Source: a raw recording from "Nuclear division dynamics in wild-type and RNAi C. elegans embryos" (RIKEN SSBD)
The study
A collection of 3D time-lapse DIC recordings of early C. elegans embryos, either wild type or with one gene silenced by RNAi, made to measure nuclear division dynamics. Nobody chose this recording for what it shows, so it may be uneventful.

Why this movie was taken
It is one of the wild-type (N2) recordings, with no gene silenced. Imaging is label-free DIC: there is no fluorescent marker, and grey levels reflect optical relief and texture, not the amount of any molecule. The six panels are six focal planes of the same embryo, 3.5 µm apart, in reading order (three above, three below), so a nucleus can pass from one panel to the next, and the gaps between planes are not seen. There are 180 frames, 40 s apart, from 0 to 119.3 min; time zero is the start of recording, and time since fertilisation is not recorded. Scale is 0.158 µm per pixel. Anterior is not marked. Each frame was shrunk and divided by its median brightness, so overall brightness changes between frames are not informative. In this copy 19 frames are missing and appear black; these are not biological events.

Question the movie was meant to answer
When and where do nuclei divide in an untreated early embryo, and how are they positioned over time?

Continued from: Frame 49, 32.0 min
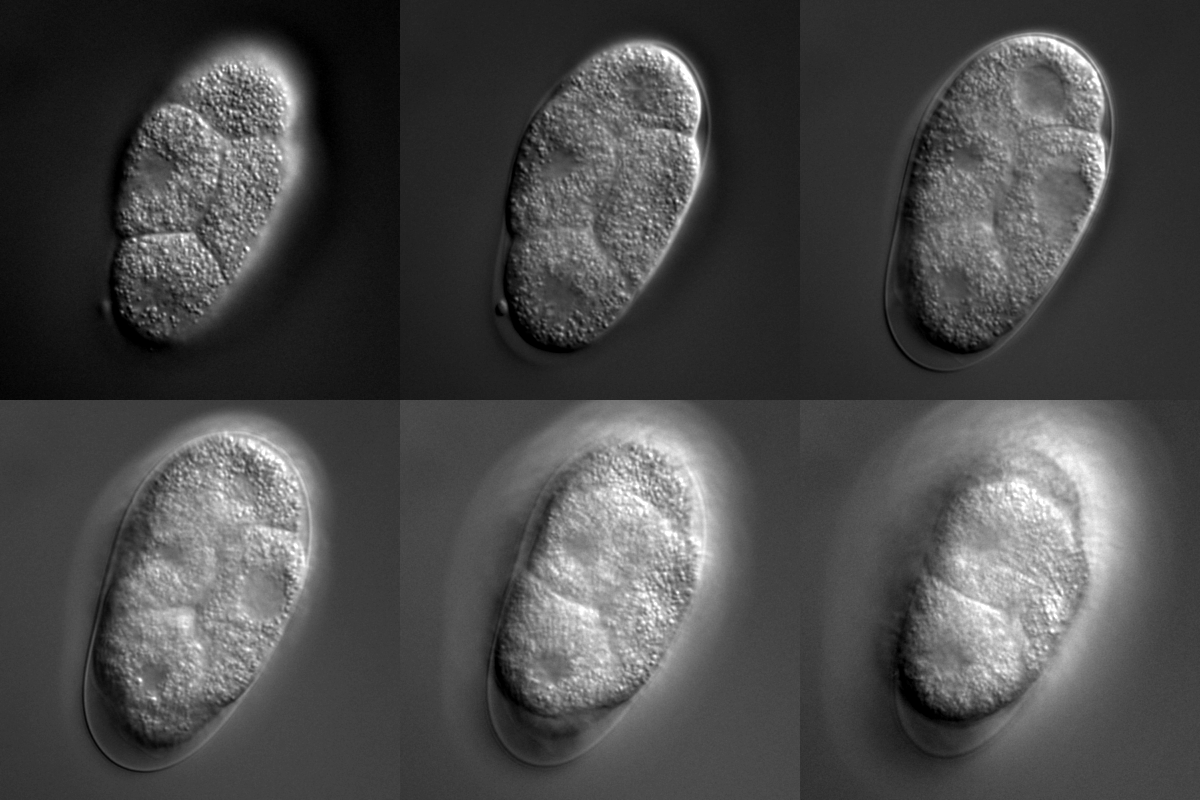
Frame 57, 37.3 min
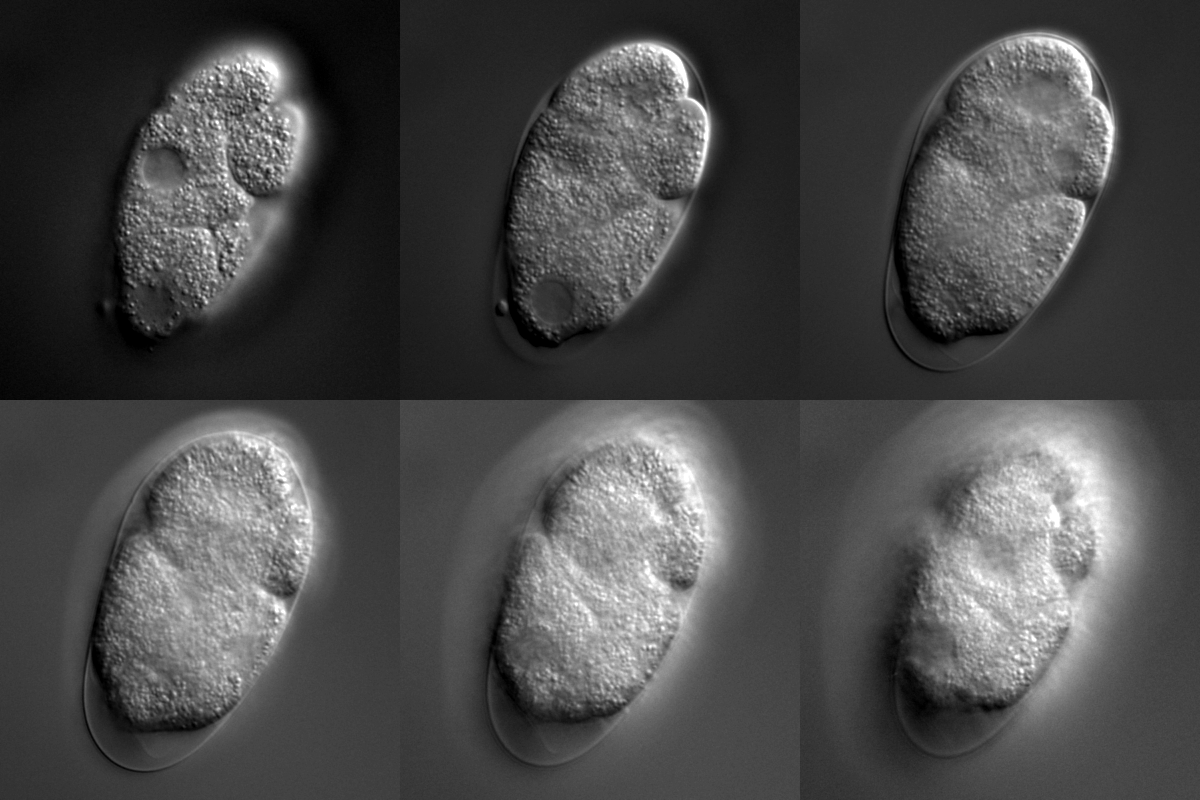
EMS has divided along the anterior–posterior axis, bringing the embryo to seven cells, with P2 still undivided. EMS's nuclear outline is clear at 32.7 min but dispersed by 34.0 min, fitting envelope breakdown. By 37.3 min a deep notch separates a small, rounded cell beside P2, the presumptive E, from the larger, more anterior MS. E's cortex bulges as if still tense from cytokinesis. This axis fits P2's Wnt and Src signals turning EMS's spindle toward their contact. From other work, the same signals lower nuclear POP-1 in E, allowing gut fate.

The four AB daughters are back in interphase. The near-plane pair, probably ABal and ABpl, have reformed nuclei that are crisp by 37.3 min; smooth areas in the deepest planes probably mark ABar and ABpr. Their earlier furrows have evidently closed.

P2's nucleus keeps a clear rim through 35.3 min, then becomes a softer, smooth patch. P2 is probably entering mitosis, again lagging its sister, but no furrow is visible.

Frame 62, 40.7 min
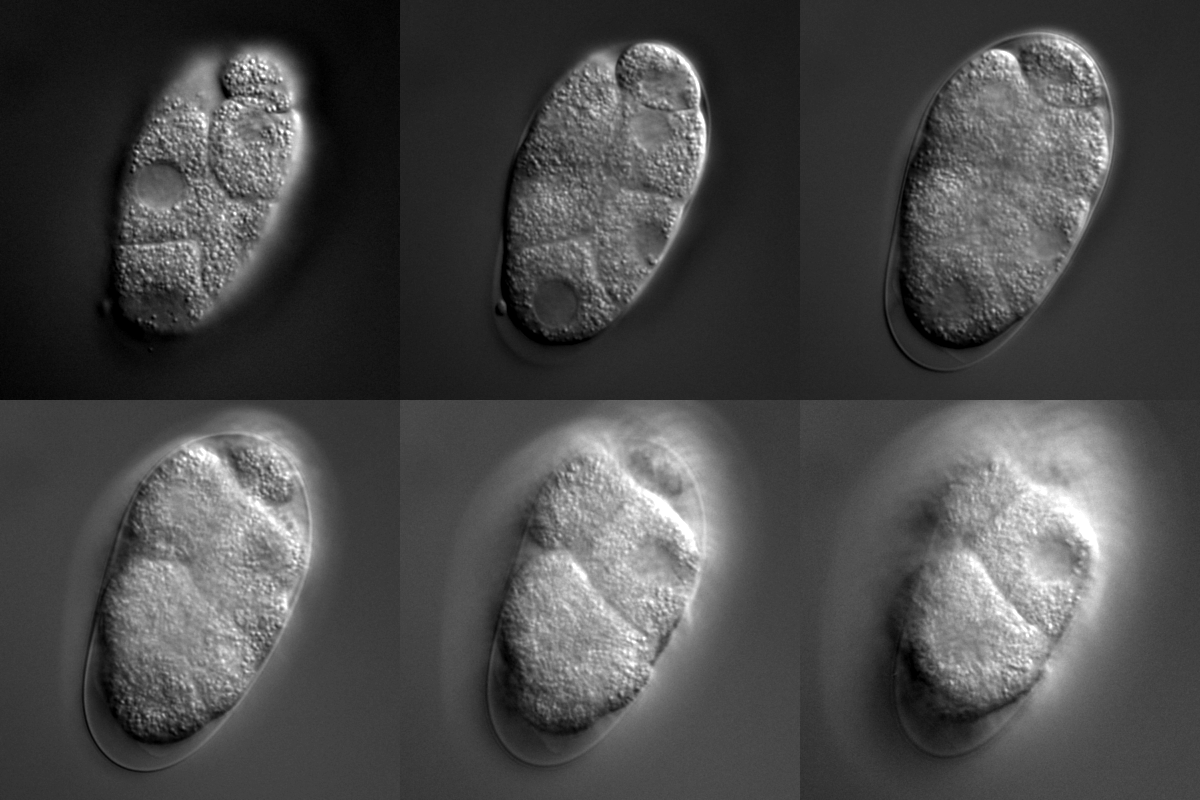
P2 has divided, taking the embryo to eight cells. A cortical notch at the posterior end marks its furrow at 39.3 min, and by 40.7 min a small, rounded cell lies beside E, with a larger sister on the dorsal side. These are most likely P3 and C. From other work, P2 reverses its polarity, so the germline daughter forms next to E; this arrangement fits. Segregation of PIE-1 and P granules into P3 would be expected but cannot be seen here.

E and MS are rebuilding nuclei, now visible in the shallower planes. ABal and ABpl keep crisp nuclei, so neither shows signs of envelope breakdown.

E also leaves the deepest planes and broadens in the shallowest one, while a deep cell, probably ABpr, spreads ventrally with its nucleus. This combination suggests that the cells are rolling around the long axis, although displacement by P2's division and relaxation of E after cytokinesis could contribute.

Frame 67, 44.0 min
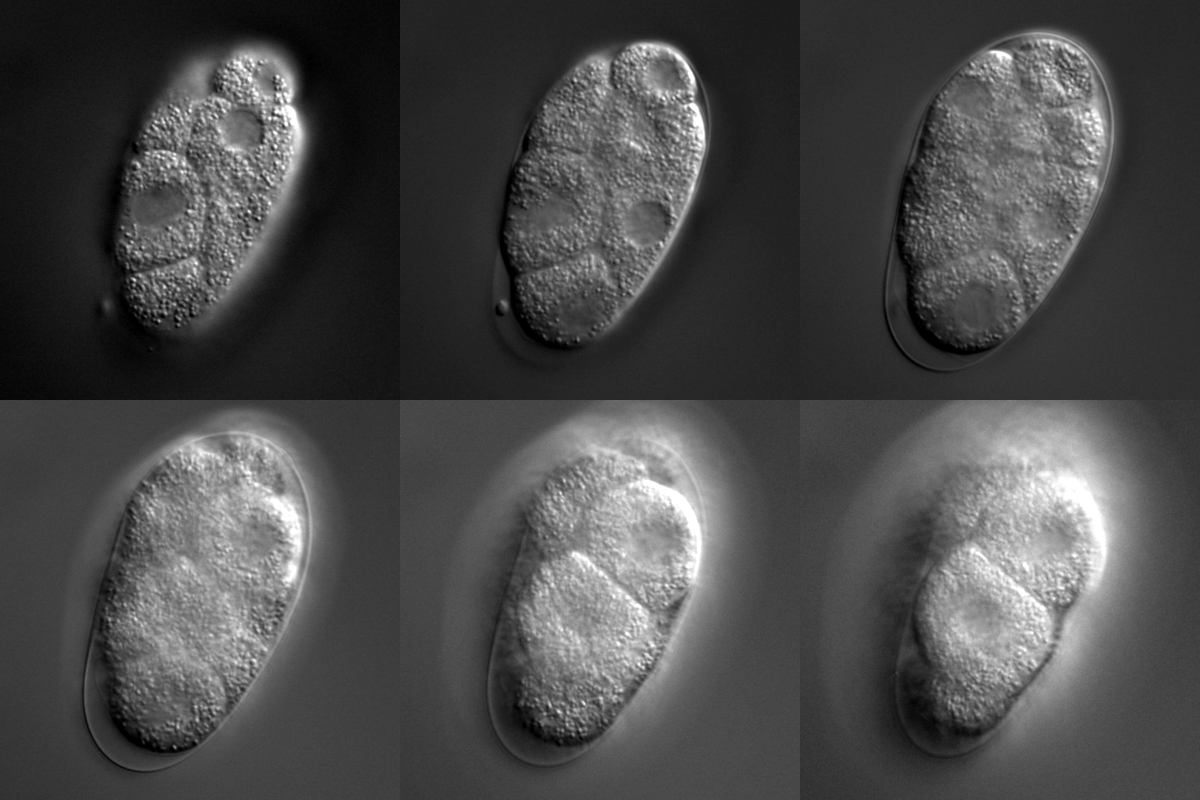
The four AB granddaughters are entering mitosis almost together, while E, MS and P3 stay in interphase. ABpl and ABal keep crisp nuclei through about 42.7 min, then their outlines soften and spread, leaving only diffuse clear areas by 44.0 min. ABpr's nucleus blurs over the same interval, and ABar shows only a soft, smooth patch. This fits late prophase or envelope breakdown; no anaphase or furrow is visible. ABpl, ABal and ABpr also round up, sharpening the grooves with their neighbours, probably as their actomyosin cortex stiffens. AB synchrony reflects their shared lineage timing.

E, MS and P3, in contrast, now have distinct nuclei, as expected from their later births and slower cycles.

E's nucleus has risen from the second plane to the first, while ABal's and ABpl's have sunk and ABpr has spread posteriorly in the deep planes. This supports the proposed roll, which brings the ventral side toward the first plane, although nuclear centring in rounding AB cells could explain part of it.

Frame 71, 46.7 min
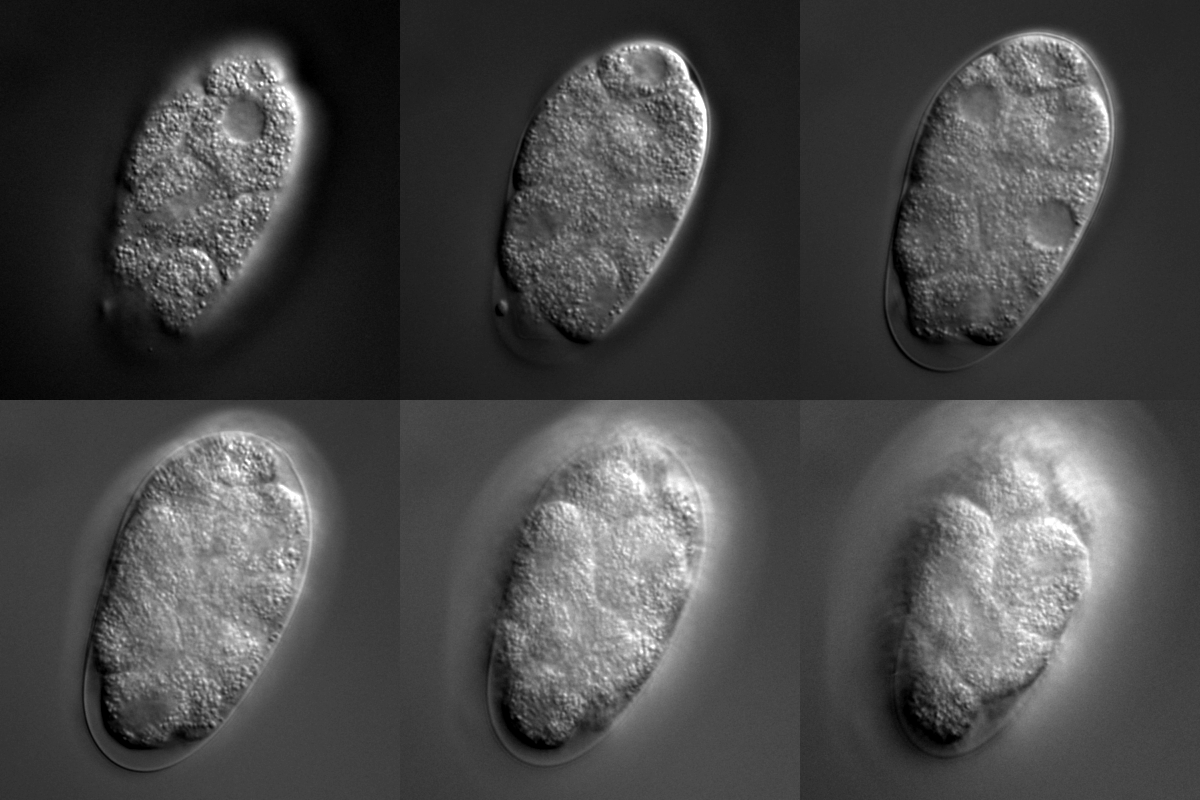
The AB granddaughters have gone from spindle assembly into anaphase and early cytokinesis nearly together, carrying the embryo toward twelve cells. Their rounded profiles hold through 45.3 min, then change sharply by 46.0 min. The deep cell that is probably ABar stretches posteriorly along the dorsal side toward C, and ABpl's clear zone draws out obliquely. By 46.7 min ABal's anterior cortex is notched, with one lobe bulging in the shallowest plane and a smooth area, probably a spindle pole or reforming nucleus, deeper on the other side. Spindle elongation and contractile-ring assembly probably drive this; complete closure is not established. From other work, Wnt signalling from C helps orient ABar's spindle, which would fit its stretch, though its poles are not resolved.

E, MS and P3 keep their nuclei, and C's is now clearer. MS's nucleus sinks from the second plane to the third while E's stays in the first, so dividing AB neighbours probably displace MS locally; continued rolling alone does not explain this.

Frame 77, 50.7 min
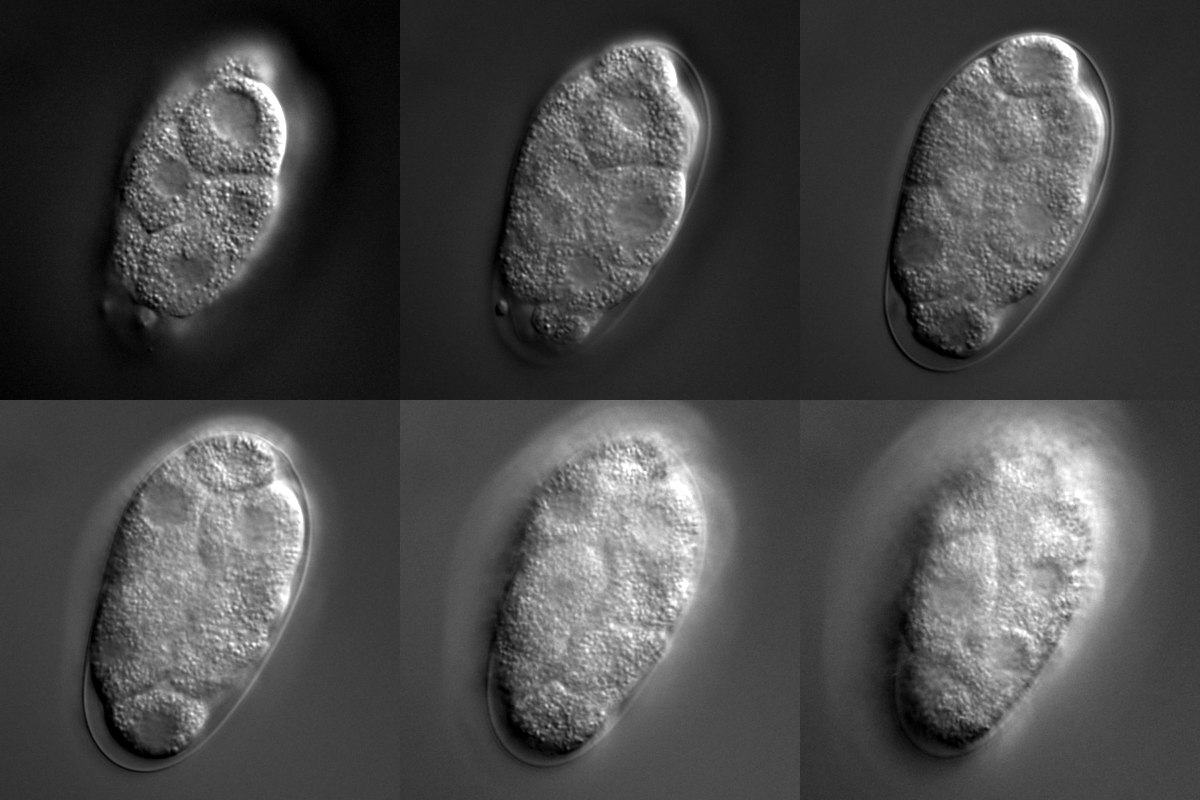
The AB lineage has completed this division round, so the embryo has reached its expected twelve cells: eight AB descendants plus MS, E, C and P3. Anterior daughters are separated by deep clefts at 47.3–48.0 min, and by 50.7 min smooth nuclear areas have appeared in several AB cells at different depths. The rounded lobes also flatten together, including those flanking the deep cleft, as cytokinetic tension probably relaxes and cadherin-based contacts spread. One rounded daughter, probably ABala, extends into the anterior fluid gap and reaches shallower planes.

MS and E have not divided. E's nucleus is large and E rounds against MS across a sharper groove from 50.0 min, suggesting that E is approaching mitosis; its persistent nuclear outline argues against envelope breakdown. MS's nucleus returns from the third plane to the second with a softer outline, supporting temporary displacement by AB divisions. Meanwhile P3's nucleus moves one plane deeper, as does C's, so local repacking as well as any whole-embryo roll is probably involved.

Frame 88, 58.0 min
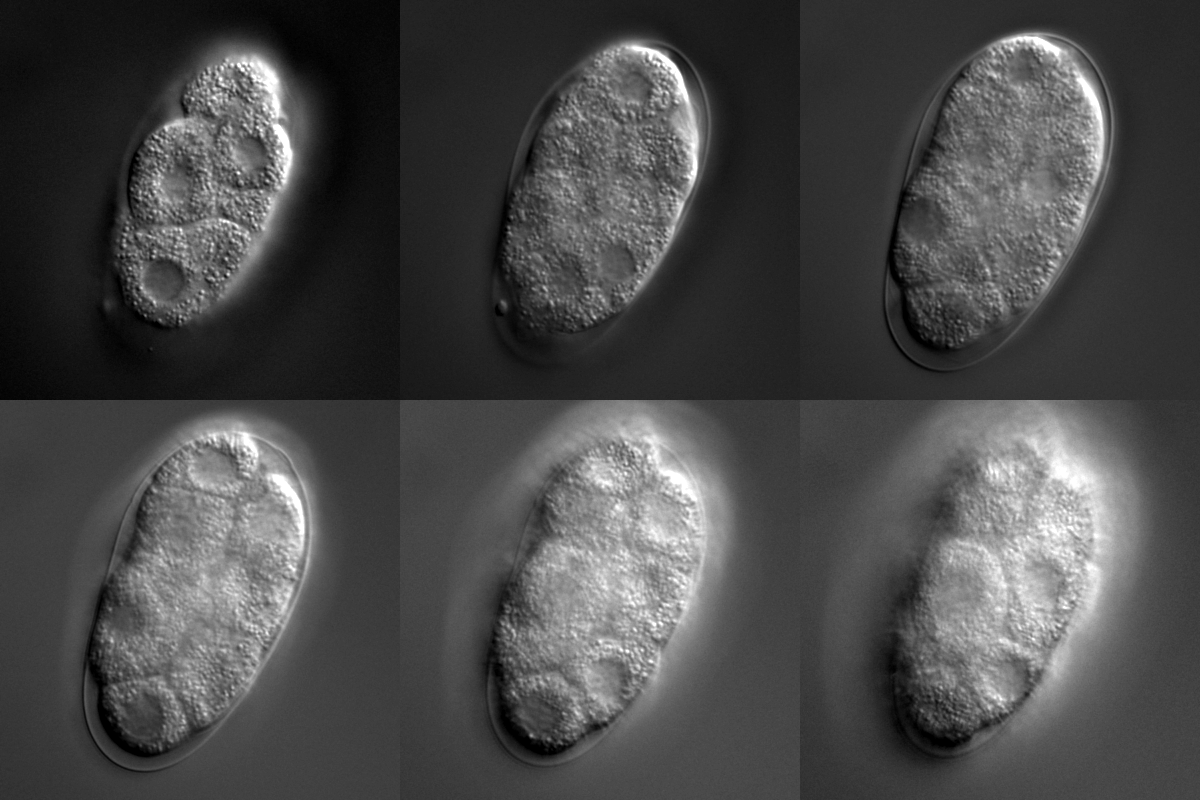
MS and then E divide along the anterior–posterior axis, taking the embryo to fourteen cells. MS goes first: at 52.7 min its nuclear outline is gone while E's large nucleus is still visible with a softening rim. By 54.0 min a deep cleft borders a rounded MSa, smooth areas mark the reforming nuclei of both MS daughters, and E is still one cell with a clear zone drawn out along the axis, probably its anaphase spindle. E's furrow follows within 40 s, leaving a small posterior Ep and a more anterior Ea with a narrow clear zone at 54.7 min. Ea's nucleus is faint by 55.3 min and crisp by 56.7 min, when Ep's is also clear nearer the posterior pole. MSa then flattens as the clefts smooth, fitting relaxation of cytokinetic tension.

The next mitoses are starting. C's large dorsal nucleus, clear at 55.3–56.7 min, has lost its outline by 58.0 min, suggesting envelope breakdown. One shallow AB nucleus turns irregular, and a deep AB cell bulges around a diffuse clear area, probably mitotic rounding, while the most anterior AB nuclei stay sharp. P3 keeps its nucleus, consistent with its slower germline cycle.

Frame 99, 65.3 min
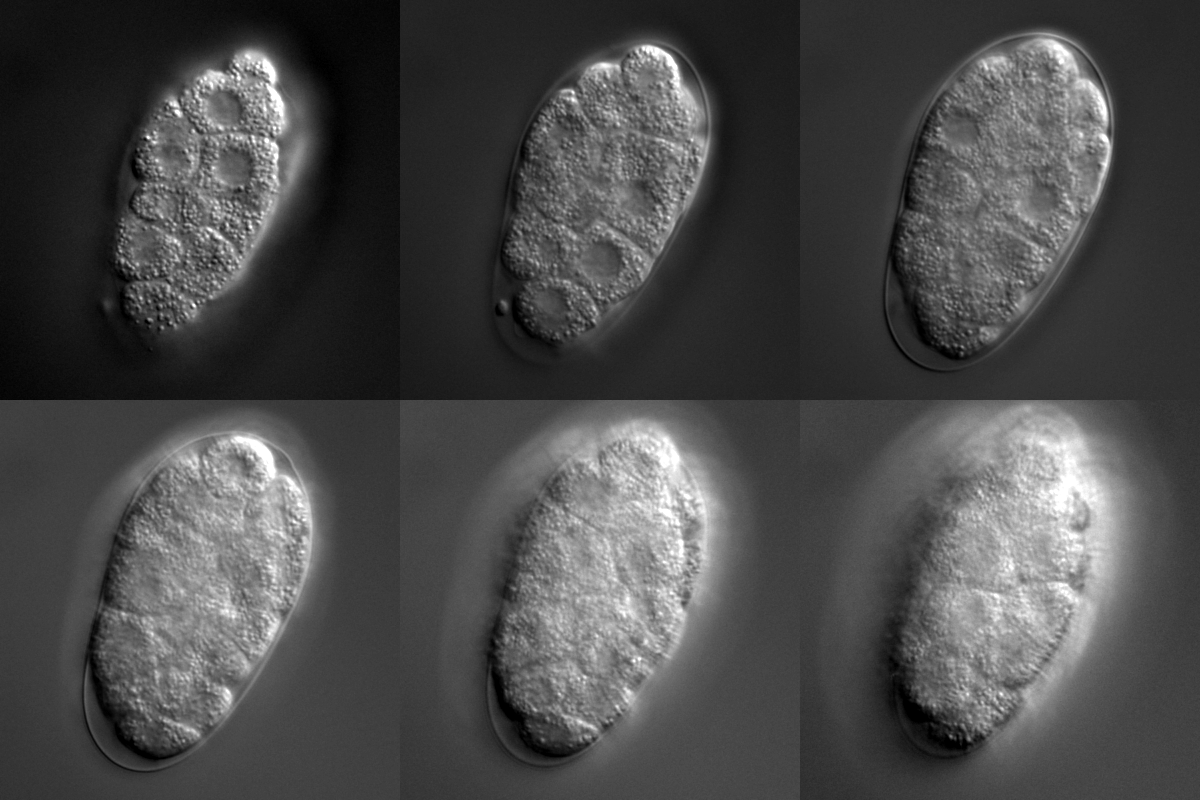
The AB lineage carries out its next near-synchronous division, taking it from eight to sixteen cells. Deep AB cells are rounded around broad clear zones at 60.6–61.3 min. The central one's zone lengthens along the anterior–posterior axis by 62.6 min, and a boundary crosses that region by 64.0 min, fitting spindle elongation followed by cytokinesis. A shallow anterior nucleus stays visible through 61.3 min and is lost by 64.0 min, when a small rounded cell stands apart at the anterior end. The AB round is therefore staggered by perhaps a minute or so, about 16 min after the previous one.

The germline cell has probably divided too. P3's nucleus near the posterior pole is still visible in the third and fourth planes at 64.0 min; by 65.3 min it is gone from there, and a small rounded cell lies in the shallow planes with a partner beneath it, so the split runs across depth. The shallow cell, beside Ep, is probably P4 and the deep one D. C had probably divided a few minutes earlier, though its furrow is not resolved; a crisp nucleus on the dorsal side from about 61 min may belong to one daughter.

By 65.3 min smaller cells tile the surface. Crisp shallow nuclei near the posterior include Ea's and Ep's, so these cells show no sign of ingressing yet. About 24 cells are expected, but not countable here.

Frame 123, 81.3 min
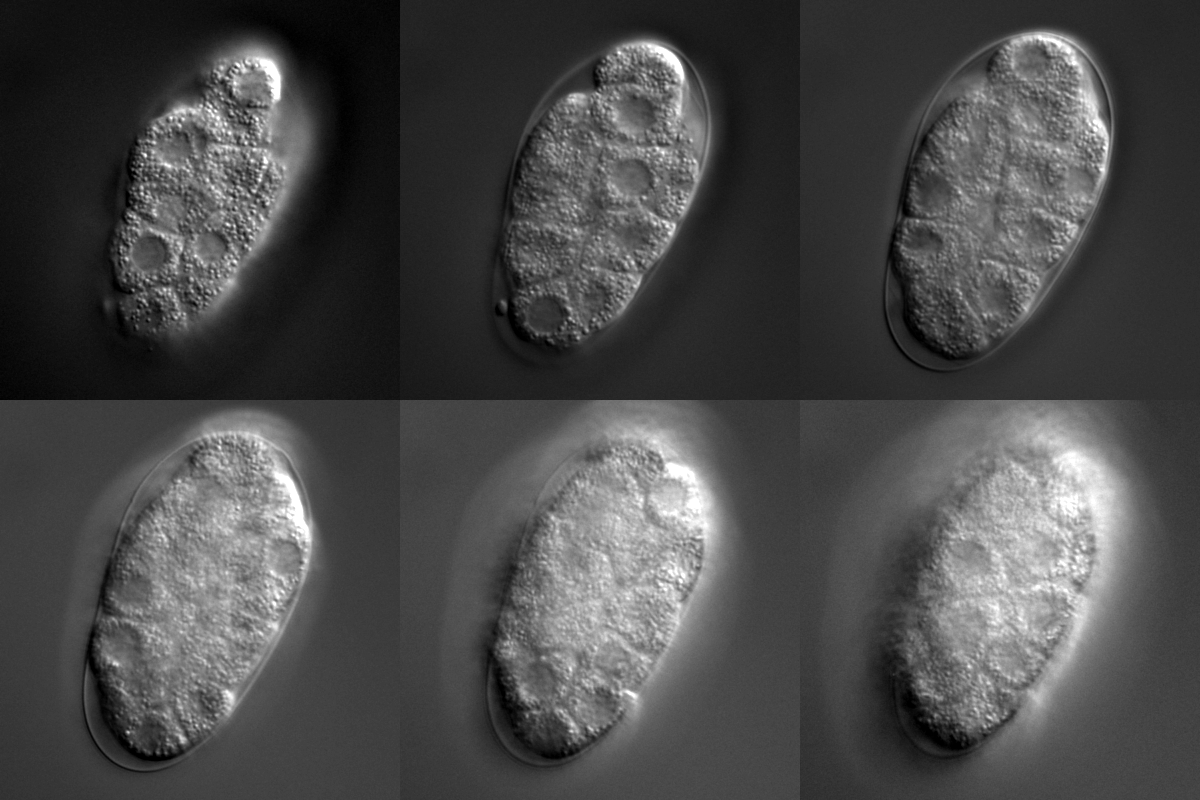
Gastrulation is probably beginning: the presumptive Ea and Ep nuclei move inward while staying crisp, one after the other. Both lie in the first, probably ventral, plane at 66.7 min. Ep's is sharpest one plane deeper from about 70 min, Ea's only from about 78 min, and granular cytoplasm lies where each had been. From other work, gastrulation starts at the 26-cell stage with these two cells (PMC3583717); apical myosin constricts them as neighbours close over, with E's lengthened cycle delaying mitosis. Neighbours have not visibly covered them, so nuclear migration or rolling remains possible, although a rigid roll would move both nuclei together.

The two large nuclei anterior to them, probably MSa's and MSp's, soften at 72.0–72.7 min and are replaced by elongated clear zones at 73.3 min. Each cell then splits, with two bulging lobes by 74.0–74.7 min, so the embryo reaches about 26 cells between Ep's descent and Ea's. The posterior-tip cell beside Ep acquires a crisp nucleus, which fits P4, and its deeper partner, probably D, also keeps one.

Many other nuclei persist, but a dorsal cell that may be a C daughter rounds up from about 77 min, and some deep AB outlines soften by 81.3 min. The next AB round may be approaching; no synchronous cleavage is evident yet.

